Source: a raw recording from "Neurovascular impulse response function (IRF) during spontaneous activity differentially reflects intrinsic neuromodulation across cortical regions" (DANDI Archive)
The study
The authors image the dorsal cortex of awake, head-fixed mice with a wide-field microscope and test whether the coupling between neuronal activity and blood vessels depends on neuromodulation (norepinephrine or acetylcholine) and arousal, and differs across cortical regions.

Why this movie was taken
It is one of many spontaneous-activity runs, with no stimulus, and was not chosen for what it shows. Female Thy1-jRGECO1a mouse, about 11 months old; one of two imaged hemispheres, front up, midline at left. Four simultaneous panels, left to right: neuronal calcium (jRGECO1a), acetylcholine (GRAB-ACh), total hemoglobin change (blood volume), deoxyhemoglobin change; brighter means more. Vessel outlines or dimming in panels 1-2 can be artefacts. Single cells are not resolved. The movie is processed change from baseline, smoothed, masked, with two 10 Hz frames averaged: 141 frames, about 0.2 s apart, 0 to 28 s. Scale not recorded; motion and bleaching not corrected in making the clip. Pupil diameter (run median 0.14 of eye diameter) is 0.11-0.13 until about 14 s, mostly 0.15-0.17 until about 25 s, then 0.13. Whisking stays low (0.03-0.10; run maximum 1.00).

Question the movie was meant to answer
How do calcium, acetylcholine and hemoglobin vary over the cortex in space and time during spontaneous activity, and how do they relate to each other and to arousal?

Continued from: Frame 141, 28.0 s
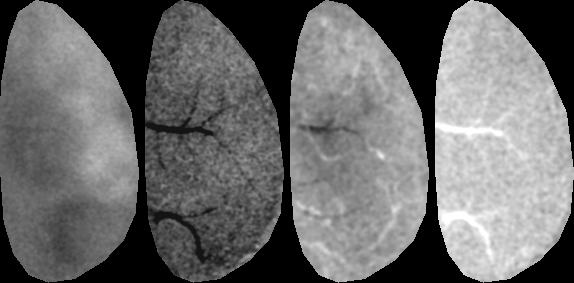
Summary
Excitatory neurons switch rapidly between activity and silence through connected networks, arterioles set blood inflow, and veins show how far supply exceeds oxygen use. At small pupil, neurons paused by territory: silence reached the back of the cortex 0.2-0.4 s after the front (7.0-7.4 s) and mostly lifted by 8.0 s; a deeper pause came at 9.4 s. Blood volume drifted more slowly, with hyperemia near 6.8 s and a milder, mainly frontal one near 11.2 s, where frontal neurons were active.

At 14.2 s, as the pupil began dilating, medial-central neurons discharged together. Blood volume rose from 14.6 s and peaked at 15.2 s. A second discharge at 16.0 s was followed by a smaller rise at 16.6 s, and a cortex-wide activation at 20.2 s by filling at 20.6-20.8 s. Blood also filled at 19.0 and 24.4 s and emptied at 17.8, 22.7 and 27.0 s. These swings were over twice as large as before 14 s. Deoxyhemoglobin usually followed by about 0.6 s, lowest near 17.2, 21.0 and 25.0 s and highest near 23.3 and 27.6 s. GRAB-ACh was higher after 14.2 s and fell after 25 s.

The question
This movie answers it partly. Calcium is regional and changes within 0.2-0.6 s; hemoglobin is broader and slower, and deoxyhemoglobin trails it. Blood volume follows calcium well beyond one burst: it correlates best about 0.4 s later, and a calcium response that is positive to about 1.2 s and then negative predicts left-out stretches (r about 0.7; shifted calcium gives under 0.5 in 95% of cases). After the 14.2 s burst the filling even matches the calcium map. The clear exception is the refill of 18.0-19.0 s, which precedes activity; those from 22.8 and 27.0 s start together with it.

GRAB-ACh mirrors deoxyhemoglobin with no lag (r about -0.9), so absorption may cause much of its variation. Its focal rises at 14.2 and 16.2 s exceed expected crosstalk, and its falls after 20.8 and 25.2 s exceed the deoxyhemoglobin change, so some release changes are likely. Larger swings accompany pupil dilation, yet continue into constriction. One dilation, without strong whisking, cannot establish an arousal effect or regional coupling differences.

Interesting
1. Medial-central neurons discharged in large domes at 14.2 and 16.0 s. These could be arousal-linked bursts or interictal-like events, as known in some GCaMP6 mice (PMC5604087). The discharge is clear; its nature is uncertain. Simultaneous electrophysiology, and counting events across runs and in wild-type mice, would separate these.

2. After 14 s both blood volume and overall calcium recur at roughly 4-5 s. Blood may inherit a neuronal rhythm, or vasomotion and neurons may share a driver such as neuromodulation; the early refill at 18-19 s shows that surface calcium is not everything. Three or four cycles are few. Measuring arteriole diameter while silencing neurons or blocking adrenergic and cholinergic receptors would test this.

3. Similar silences recurred in the same territories: an oblique frontal strip at 9.2 and 11.6 s, and a frontolateral-to-medial band at 21.6 and 26.0 s, resembling 7.0 s. They occur at small and dilated pupil. Fixed connectivity may shape local "down" states. Recurrence is fairly sure; the mechanism is a guess. Clustering silences across runs, with laminar recordings and local or thalamic inactivation, would test it.

